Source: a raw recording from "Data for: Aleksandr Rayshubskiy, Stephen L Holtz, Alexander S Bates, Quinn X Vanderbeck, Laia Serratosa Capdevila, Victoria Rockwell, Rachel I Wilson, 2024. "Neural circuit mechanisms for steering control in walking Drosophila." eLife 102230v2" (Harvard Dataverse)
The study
The deposit includes two-photon imaging of the central complex in living Drosophila, inferred to be tethered on a ball: 177 trials of 60.5 s from four experimental and four control flies. Labels suggest GCaMP6f (calcium indicator) in E-PG compass neurons (60D05), with pump puffs, presumably ATP, meant to activate P-EN1 neurons through the ATP-gated channel P2X2.

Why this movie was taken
It is one control trial of many, with P2X2 but no P-EN1 driver (inferred), and was not chosen for what it shows. Top: green is inferred GCaMP6f, magenta the red detector (source unknown). Bottom: green dF/F of the same field, black-red-yellow-white for 0 to 2.3; F is each pixel's 20th percentile. Pulses on an unlabelled channel, inferred to be puffs, at 3.4, 11.4, 18.4, 24.7, 31.4, 38.0, 45.0, 51.7 and 58.4 s; substance, dose and site are not recorded. 250 frames, 0.2420 s each; each averages 3 volumes of 16 planes (nominal step 5 µm), so depths overlap. Smoothed, no motion correction: brain movement can change dF/F. Neuropil not named; orientation and scale unknown; walking not shown.

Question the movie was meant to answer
Without the P-EN1 driver, how does the green signal vary in place and time, and does it bear any relation to the puffs?

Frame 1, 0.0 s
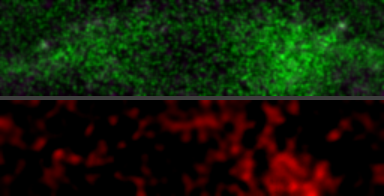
The tissue is part of the central complex of a living fly, and its E-PG compass neurons probably supply the GCaMP6f signal, which brightens when calcium rises in active neurites. From other work, E-PG cells take input in wedges of the ring-shaped ellipsoid body and send axons to the protocerebral bridge, where they contact P-EN cells. Local excitation and broad inhibition keep one "bump" of activity in the ring, mirrored in each half of the bridge, as a heading estimate. When the fly turns, P-EN1 cells, whose return projections are offset, push the bump around. Puffing ATP onto P-EN1 cells that carry P2X2 should shift it artificially. This fly presumably lacks the driver, so the test is whether puffs alone, or stray P2X2, alter E-PG activity, against a bump that can move spontaneously.

Before the first pulse, E-PG activity is already uneven. Two broad regions of GCaMP signal flank a dimmer middle, perhaps the two halves of the bridge. Because raw brightness also reflects neurite density and expression, the dF/F is the better guide: one coherent patch in the brighter region stands moderately above its own baseline, as a bump might. The weak scatter elsewhere is mostly within noise, so no matching second bump is clear.

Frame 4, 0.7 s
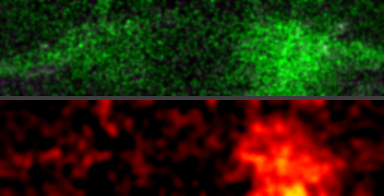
E-PG neurites in the brighter region are raising their calcium well before the first pulse, so this rise is spontaneous with respect to the puffs. GCaMP dF/F climbs at each step over 0.7 s, with the peak roughly doubling to about 1.5, and the modest patch becomes a broad, coherent domain filling much of that region. It grows mainly in place, spreading away from the edge of the field where it began. GCaMP6f responds faster than this climb, so firing probably kept building rather than coming as one brief burst, though smoothing may stretch it. In other work the bump strengthens as flies walk or turn, but walking is not shown here. The small landmarks flanking the tissue barely shift sideways, making lateral brain movement an unlikely cause; a change in depth is harder to exclude.

The other region stays at scattered noise. This weakens the two-halves-of-the-bridge reading, unless the partner bump lies outside the field.

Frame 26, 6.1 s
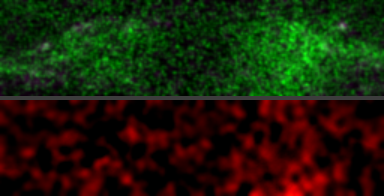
The E-PG neurites have lost their strong bump-like activity, and the calcium in the brighter region has returned close to baseline. GCaMP dF/F was highest at 1.0 s, with a lesser peak at 1.7 s, and sagged unevenly by 2.4-3.4 s, before the first pulse. After the pulse it rallies: along the edge of the field where the domain first appeared it climbs from about 0.5 at 3.4 s to 0.8 at 3.9 s and 1.05 at 4.9 s, as high as at the start, while the inner part fades. It then collapses by 6.1 s, leaving a weak remnant.

GCaMP6f clears quickly enough to follow this last drop, so firing probably fell sharply. The bump may have slid beyond the field or to poorly sampled depths, which the retreat to the edge suggests, or weakened in place; in other work its amplitude varies with turning speed (PMC5440168). The other region gains no coherent domain, so no handover within view is evident. The landmarks stay put, arguing against sideways brain movement.

The rally follows the pulse within about 1.5 s, but swings of this size preceded the pulse too. The collapse comes 2-3 s after it, so one pulse cannot separate either change from spontaneous fluctuation.

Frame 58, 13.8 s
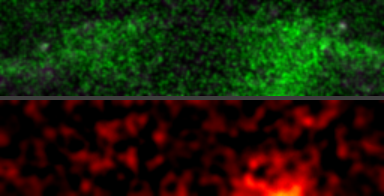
The E-PG neurites in the brighter region become active twice more, and the first episode needs no puff. After a brief flicker at 6.8 s and near-baseline quiet at 7.3-8.7 s, GCaMP dF/F rises from 9.2 s into a broad domain reaching about 1, then fades to a weak haze by 11.2 s, all before the second pulse at 11.4 s. Calcium is at its low until 11.9 s and up again at 12.1 s, with a peak near 1.2, now concentrated along the edge of the field where activity first appeared and reaching faintly toward the dim middle. It then fluctuates there, and is again near 1.1 at 13.8 s.

The second episode follows the pulse within about 0.7 s, so a puff effect is possible, as it was for the smaller rally after the first pulse. However, a similar rise has just occurred without a pulse, so spontaneous fluctuation explains both as well. The bump probably strengthens and weakens around a similar heading, or drifts in and out across that edge; the later edge-confined activity suggests that part of it lies outside the field. The other region still shows only scattered noise.

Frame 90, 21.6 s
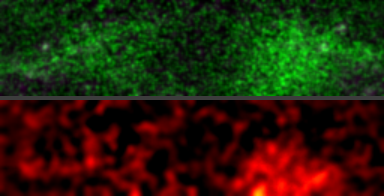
The E-PG neurites in the brighter region keep cycling between weak and strong activity, and for the first time the dim middle joins in. After a peak near 1.3 at 14.3 s, GCaMP dF/F falls by 15.1 s, partly recovers to about 1 at 16.0-16.5 s with no new pulse, and persists weakly until a drop to a small remnant at 18.4-19.0 s, around the third pulse. At 19.2-19.4 s a faint band lights up along the middle's field edge, to about 0.4-0.5, before the main domain has regrown. The strongest activity then shifts from that side into the brighter region, peaking near 1.9 at 20.2 s. The band lasts until about 21 s, and the domain has eased by 21.6 s.

This order suggests that the bump returns by way of neurites in the middle, as if sliding along a ring that lies partly outside the field. The other region brightens only faintly, without a domain of its own, so no partner bump is clear.

The middle's rise comes about 0.8 s after the third pulse, as quickly as the rise after the second, so a weak puff effect stays open. Comparable rises occur unprompted, so ongoing fluctuation or drift remains sufficient.

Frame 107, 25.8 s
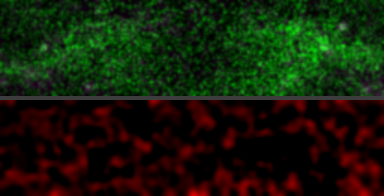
The E-PG neurites in the brighter region go through one more quick burst, flicker, and then fall silent. GCaMP dF/F drops from a broad domain to weak haze by 22.4 s, regrows from the edge of the field at 23.1 s to a peak near 1.1-1.3 at 23.6-23.8 s, and is already weaker at 24.3 s. A smaller rebound at 24.5-24.8 s reaches about half to three-quarters of that strength. After the pulse at 24.7 s only a remnant lingers at that edge at 25.0 s, and by 25.8 s most of the domain is at or below its baseline. The raw glow that remains there probably reflects neurite density and resting calcium.

Drops this quick, within 0.7 s, suggest that firing nearly stops between bursts, or that the bump slips out of view and returns. The burst came without a pulse, whereas the fourth pulse coincides with the final fall. It therefore brings no immediate excitation, unlike the second and third pulses, which weakens the case for a puff-driven response. The other region gains no matching domain when this one empties.

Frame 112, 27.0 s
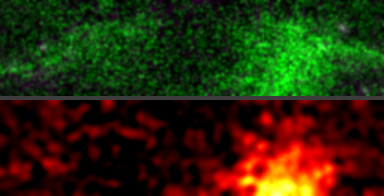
The E-PG neurites in the brighter region fall fully silent, then fire their strongest burst so far. GCaMP dF/F there is near or below baseline at 26.0 s. A faint rise appears by 26.2 s and is clear along the edge of the field by 26.5 s. It then climbs steeply to about 1.7-1.8 at 27.0 s, spreading inward while staying strongest at that edge. The raw signal brightens too, and the landmarks move little, so sideways brain movement is unlikely. Such a steep climb suggests that many E-PG cells start firing together, or that a bump slides in from beyond the edge.

The rise starts about 1.5 s after the fourth pulse, later than those after the second and third. Rises of some kind have therefore followed all four pulses within about 1.5 s, so a delayed puff effect is somewhat more plausible, but their sizes and delays differ and unprompted bursts occur every few seconds, so coincidence remains likely. The other region stays at scattered noise.

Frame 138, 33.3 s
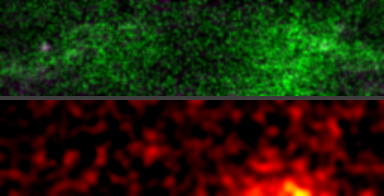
The E-PG neurites in the brighter region stay intermittently active, but the active part now shifts within the region. GCaMP dF/F weakens and narrows toward the edge of the field by 27.9 s, and by 29.2 s a broader domain, above 1, reaches farther inward. Only an inward haze remains at 30.1 s, with the edge itself quiet. Calcium has rebuilt by 30.6-30.9 s, before the fifth pulse at 31.4 s, then concentrates at the edge, near 1.8 at 32.3-32.6 s, before shrinking to a bright remnant there by 33.3 s.

Because this rise began before the pulse, it adds little support for puff-driven excitation, although the later edge peak could include a puff effect. Different E-PG neurites probably take turns as the bump drifts back and forth across the edge. The landmarks shift together by about 3% of the field's height near 29 s, too little to explain the inward spread, and they are back in place when the edge falls quiet. The other region still shows no partner bump.

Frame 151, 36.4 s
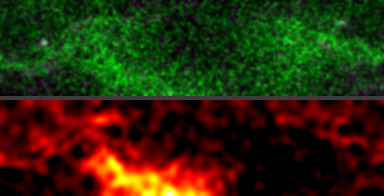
The E-PG population now moves its activity to a different set of neurites: the first clear handover within view. The remnant in the brighter region lingers at the edge of the field until 34.3 s, flares near 34.8 s, then regrows inward to a broad domain near 1 by 36.0 s. At 36.2 s that domain has collapsed, and faint patches appear along the far side of the dim middle, with a quiet gap between. By 36.4 s the old region is at or below baseline, while GCaMP dF/F approaches 2 in a domain running from the other region into the middle.

This reciprocal switch suggests one bump jumping, or passing outside the field or faster than the sampling, with broad inhibition probably silencing the old site. It favours a ring such as the ellipsoid body over two mirrored bridge halves, and weakens my earlier idea of fluctuation around a similar heading. A fast turn could drive it, but walking is not shown. Both landmarks shift together by 3-4% of the field's height, so brain movement may distort the domain's edges, but probably cannot create such a swap.

The switch comes about 5 s after the fifth pulse and before the sixth, so it is probably spontaneous.

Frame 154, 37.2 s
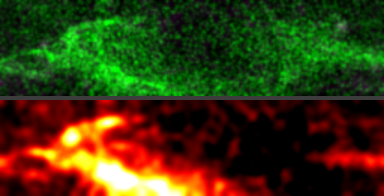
The E-PG neurites in the newly active region fire more strongly, and their activity spreads farther from the old site. Within 0.8 s, GCaMP dF/F there climbs from near 2 to beyond the 2.3 limit of the scale. The strongest part extends from the dim middle outward, as expected of a bump still travelling round a ring, while the formerly brighter region stays mostly at or below baseline, consistent with continued inhibition.

From 36.7 s a thin curved rim and then a lateral strand light up beside the domain, and by 36.9 s a fainter strand appears on the opposite side. The rim and strands keep brightening with the domain while the landmarks, displaced at 36.2-36.7 s, return to place by 37.2 s. Calcium in E-PG neurite bundles is therefore the likelier source, although movement may sharpen the outlines. In other work E-PG cells send axons out of the ellipsoid body to the bridge and gall, and those innervating different sides of the bridge exist (PMC5440168), so strands on both sides could carry output from one bump; their identity is not shown.

All this precedes the sixth pulse at 38.0 s, so that puff cannot have caused it.

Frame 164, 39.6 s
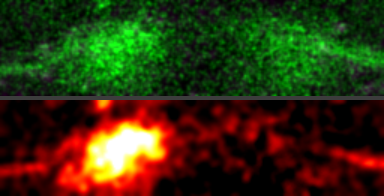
The active E-PG neurites draw together into one compact domain as the bump moves on, leaving the dim middle and settling inside the newly active region. At 37.2 s, GCaMP dF/F was strongest in a band reaching the middle along the field's edge. That tail shortens by 37.9 s as calcium rises deeper in the region, and by 39.6 s a domain still beyond the 2.3 limit stands clear of that edge. This graded path fits a bump travelling round a ring by recruiting neighbouring wedges while inhibition silences those behind.

The curved rim and adjoining strands stay bright until about 38.2 s and then fade as the edge-side activity empties, although the landmarks hardly move. They probably contain neurites of the E-PG cells that are now falling silent. A small spot at the opposite edge of the field brightens and fades with the domain, perhaps another bundle of active neurites. The old region recovers only to scattered noise, so no second bump appears.

The sixth pulse, at 38.0 s, falls within a shift already under way by 37.7-37.9 s. The bump neither jumps nor reverses after it, so no puff effect is evident, though a subtle one could be hidden.

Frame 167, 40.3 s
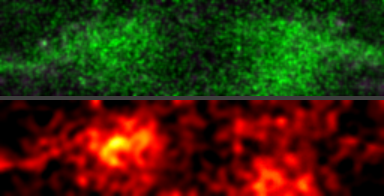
The old region, active for the first 36 s, stirs again while the newer site weakens, so the E-PG population briefly supports two active sites. In the region that took over at 36.4 s, GCaMP dF/F eases from beyond 2.3 but is still near 2 at 40.1 s, when a diffuse rise already fills much of the old region. By 40.3 s the first domain has dropped to about 1.6 at its peak, while the old region gathers calcium at the field edge, near 1, where its earlier bursts were strongest.

The middle stays weak. This looks more like a jump, or a route outside the sampled field, than the graded travel described before. Residual calcium in E-PG cells that have stopped firing could also produce the overlap. The landmarks shift together by 2-5% of the field's height as the second frame of this rise is taken, so movement may alter the domains' shapes, but the rise was present at 40.1 s, before that shift, and movement hardly explains opposite changes.

The rise starts about 2 s after the sixth pulse, within the delay of earlier rises here, so a puff effect cannot be excluded; the unprompted outward switch makes spontaneous change sufficient.

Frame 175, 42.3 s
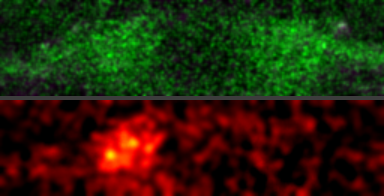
The E-PG population does not complete a handover: the newer site keeps the bump while the old region stirs only briefly. By 40.6 s GCaMP dF/F at the newer site has rebounded to near 2 and the old region is close to noise. A second, broader rise, to about 1, fills the old region at 41.3-41.5 s while the newer site weakens somewhat. By 42.0 s the old region is quiet again, and the newer domain persists near 1.3 but smaller.

This resembles two sites competing, with inhibition probably suppressing the challenger before it takes over. Residual calcium explains the overlap poorly, because the newer site recovers after the first challenge. Averaging three volumes could blend rapid alternation into apparent coexistence. The landmarks are nearly back in place by 41.5 s while the old region is still active, so brain movement is unlikely to explain the second rise.

No pulse falls here, and a second challenge without a new puff weakens the case that the sixth puff caused the first.

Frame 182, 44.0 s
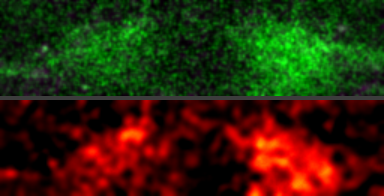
The E-PG activity at the newer site loses its grip, and the old region mounts its strongest challenge since the 36 s switch. GCaMP dF/F at the newer site falls from about 1.3 to below 1 by 42.5 s while the old region stays at noise, so a visible rival did not cause that drop. The newer site then only flickers: a small focus at 43.2 s, and a broader domain near 1.2 at 43.7 s. The old region stirs faintly at 43.5-43.7 s, then jumps to a broad domain of about 1.3 at 44.0 s as the newer site shrinks.

A weakened bump probably exerts less inhibition, freeing E-PG cells elsewhere to fire. The middle remains quiet, again favouring a jump or an unseen route over graded travel. Both sites are still active, so this is not yet a completed return. The landmarks shift by only 1-3% of the field's height, so brain movement is unlikely to produce the jump. The rise precedes the seventh pulse at 45.0 s, so that puff did not start it.

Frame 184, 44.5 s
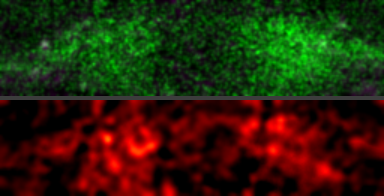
The old region's challenge fades within half a second, leaving the E-PG population with weak activity at both sites and no clear winner. GCaMP dF/F in the old region falls from about 1.3 at 44.0 s to about 1 at 44.2 s, then breaks into separate patches below about 0.9 by 44.5 s. The newer site does not rebound as it did after the first failed return: its small foci stay near 1 amid a broader, patchy haze.

With both sites low, this looks less like one site suppressing the other than like a generally weak bump, probably with too little local excitation to hold one place. The bump could also have moved to neurites outside the sampled field. The landmarks shift only slightly together, so brain movement may add to the patchiness but hardly explains the loss.

The seventh pulse has not yet come, so this unsettled state is the baseline against which it must be judged; a rise at either site afterward would be weak evidence for a puff effect.

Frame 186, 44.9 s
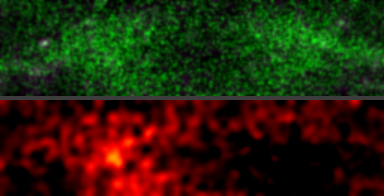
The E-PG population settles its stalemate for now in favour of the newer site, so "no clear winner" described only a brief pause, and I gave up on a rebound there too early. The old region gives way first: its patches, below about 0.9 GCaMP dF/F at 44.5 s, have mostly sunk toward baseline by 44.7 s. Much of it is at or below baseline by 44.9 s, with only weak haze along one side, and its raw signal dims as well. The newer site changes less, its scattered foci gathering around a core near 1.3, well short of its earlier strength beyond 2.3.

This order suggests that the challenger's firing lapsed and freed the newer site to rebuild through local excitation; renewed inhibition from the newer site probably helps keep the old region quiet. The landmarks shift together by about 3% of the field's height, which may change the domain's outline but hardly empties a whole region.

The seventh pulse, at 45.0 s, cannot explain a shift already visible at 44.7 s. Further growth at the newer site would therefore continue a trend that began before the puff.

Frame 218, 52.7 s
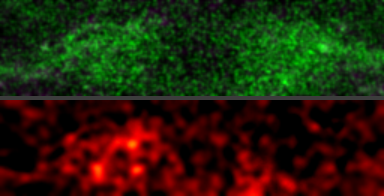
The E-PG population keeps its bump at the newer site for nearly eight seconds, but after a short surge only weakly. Activity already growing before the seventh pulse climbs to a compact domain near 1.7 GCaMP dF/F at 45.4 s, falls below 1 by 46.2 s and spreads as a band along the dim middle's field edge until about 46.9 s. It then fades to small foci below 1, weakest near 50 s, regrows at the same site by 51.5 s and stretches again along the middle's edge at 51.8-52.2 s. By 52.7 s it is patchy, and a modest patch has appeared at the edge of the old region next to the middle, as if the bump were moving that way.

At 50.1 s the old region sits largely at or below baseline although the newer site is weak too. My 44.0 s idea that a weakened bump frees its rival was therefore too simple; drive to the whole network may have dipped, or the bump may have left the sampled depths.

The surge peaks within 0.4 s of the seventh pulse, so a puff could have boosted it, but it began at 44.9 s. The 51.5 s regrowth, and the start of its spread toward the middle, likewise precede the eighth pulse at 51.7 s.

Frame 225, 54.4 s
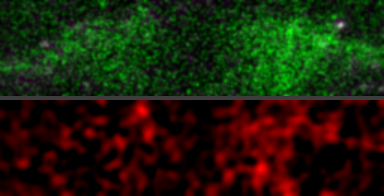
The E-PG population passes its weak bump back to the old region, but cannot hold it there. The newer site drops from a patchy domain near 1.2 GCaMP dF/F to noise by 53.2 s, while the old region's edge patch grows to about 1.1. The strongest edge activity moves from the middle's side of the old region at 52.7 s toward its far side by 53.2-53.5 s, continuing the spread already under way along the middle.

This graded path suits a bump travelling between neighbouring wedges, unlike the 36 s switch, where a quiet gap separated the two sites. By 53.9 s the old domain has broken up, and by 54.2 s both sites are near noise, so drive to the whole network probably sagged, or the bump left the sampled field. Only a weak, broad haze returns to the old region at 54.4 s. The landmarks shift only slightly, so brain movement hardly explains the transfer.

The switch develops 1-2 s after the eighth pulse, within the delay of earlier post-puff rises, so a puff effect stays possible. However, the spread toward the middle had begun by 51.5 s, before that pulse, and the unprompted 36 s switch makes spontaneous change sufficient.

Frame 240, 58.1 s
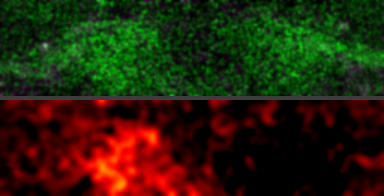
The E-PG population returns its bump to the newer site, slowly at first and then quickly, showing that the old region's recapture was brief. The old region's haze breaks up by 54.9 s, and much of that region is at or below baseline from 55.2 s. For about 1.5-2 s the newer site also stays weak, with only loose patches gathering there. A small focus at 56.4 s grows by 57.3 s into a coherent domain near 0.9 GCaMP dF/F, then roughly 1.3 by 58.1 s, spreading to the field edge and toward the middle.

Such acceleration suits local excitation taking hold once enough neighbouring cells fire together. The old region falls silent about 2 s before the domain consolidates, so inhibition from a strong rival is unlikely to have silenced it; loss of drive, or a bump outside the sampled field, fits better. Raw signal brightens at one site and dims at the other, and the landmarks, displaced slightly near 57 s, are back by 58.1 s, so movement cannot account for the surge.

The surge comes about 5-6 s after the eighth pulse and precedes the ninth at 58.4 s, so it is probably spontaneous. Any further growth would continue this trend.

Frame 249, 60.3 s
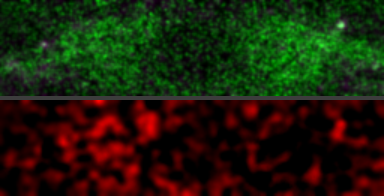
The E-PG population draws its bump into one compact, strong domain at the newer site, then loses it almost entirely within about a second. GCaMP dF/F climbs from about 1.3 to near 1.6 by 58.8 s, still spread along the field edge. By 59.3 s it nears 1.8 deeper in the region, clear of that edge, much like the 37-39.6 s path and again suggesting that neighbouring wedges are recruited as others are silenced. The domain shrinks by 59.5 s, falls to about 1.2 by 59.8 s and is scattered haze by 60.3 s.

The old region recovers only from below baseline to noise, so inhibition probably lifted without a rival bump forming, or the bump left the sampled field. The landmarks shift by only 1-2% of the field's height, so sideways movement hardly explains the collapse.

The ninth pulse, at 58.4 s, falls within a rise already under way, though it could have shaped the peak or collapse. Across nine pulses, rises, declines and handovers follow no consistent pattern and also occur unprompted. This favours spontaneous dynamics, but one trial cannot exclude a small puff effect.

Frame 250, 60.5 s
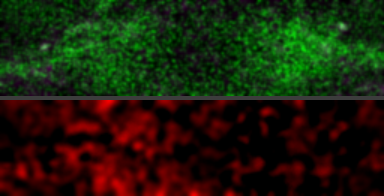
The E-PG population ends the trial without a clear bump in view. At the newer site, GCaMP dF/F remains a weak haze, mostly well below 0.9, and its patches rearrange from one frame to the next without gathering into a domain. The old region stays near or below baseline, so neither site is visibly taking over. Firing is probably low across the sampled neurites, or the bump has left the sampled field.

A faint curved outline and the lateral strands remain visible in the raw signal around the newer site, but they are no brighter than in the preceding frame and show little dF/F. This is probably resting fluorescence in the same neurite bundles, whose strong brightening at 36.7-38 s went with firing nearby.

The haze has not rebuilt by 2.1 s after the ninth pulse, so this puff adds no support for delayed excitation, though recording stops before any later response could show.

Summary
E-PG neurons, the probable source of the GCaMP signal, are known to hold a heading estimate as one bump of activity, thought to be kept by local excitation and broad inhibition. Here, calcium in one region rose and fell every few seconds until 36 s, often within a second, with near-silence at 25.8 s and a band reaching into the dim middle at 19.2-21 s. By 36.4 s activity had switched to a second region while the first fell to baseline. The new domain exceeded 2.3 dF/F from about 36.7 s and drew into a compact patch by 39.6 s, as a travelling bump might. From 40 to 45 s the old region challenged repeatedly but failed (40.3, 41.3-41.5 and 44.0 s). The newer site surged briefly at 45.4 s, then stayed weak. At 52-53.5 s activity crossed the middle step by step into the old region, but soon lapsed; the newer site rebuilt by 58.1 s, peaked near 59.3 s and collapsed, leaving haze at 60.5 s. This suits a bump on a ring, probably the ellipsoid body, but neither the neuropil nor inhibition is shown directly. After the 36 s switch settled, the two regions did not vary reciprocally from moment to moment, and both were often quiet together.

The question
The movie answers the first part fairly clearly and the second only partly. GCaMP activity varies mainly as broad domains that burst, fade and move between two regions. No consistent relation to the puffs is evident: averaged over the pulses, neither region changes more than at shifted times. Rises follow the first four pulses within about 1.5 s, but with different sizes and delays. Similar rises come unprompted (0.7, 9.2-10.0, 23.8 s), and changes around the fifth to ninth pulses, including the surge near the seventh and the spread toward the middle before the eighth, had already begun. The largest switch (36.0-36.4 s) comes 5 s after a pulse. In another control fly, strong bursts and changes of site occur in a trial with no puff logged, whereas a fly inferred to carry P2X2 in P-EN1 neurons shifts its activity after puffs more than at shifted times. One trial with nine pulses, unknown walking, possible depth shifts and an uncertain puff identity cannot exclude a small or delayed effect.

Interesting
1. Activity strength changes several-fold at one site within a second or so (25.8 to 27.0 s). Drive to the network, perhaps tied to turning, which is known to alter bump amplitude (PMC5440168), may set bump strength separately from position. I am confident of the change, much less of the cause; a bump leaving view could contribute. Record walking with motion-corrected imaging of the whole ring.

2. The bump seems to change site in two ways. At 52-53.5 s it crossed the middle in steps, but at 36.2 s a quiet gap separated the sites, and at 40.3, 41.3-41.5 and 44.0 s both were active with the middle weak. The bump may sometimes jump between places instead of travelling. Confidence is low to moderate, because averaging could blend rapid alternation and a route may be unseen. Image all wedges faster, and weaken candidate inhibitory neurons such as Delta7 or ring neurons.

3. Both regions fell quiet at 54.2-56.9 s and again by 60.3-60.5 s. The network may lose its bump, and its position on return may not match the earlier one. Confidence is low, because activity could lie outside the field. Full-ring imaging, in darkness and with a visual cue, could show whether position is remembered.

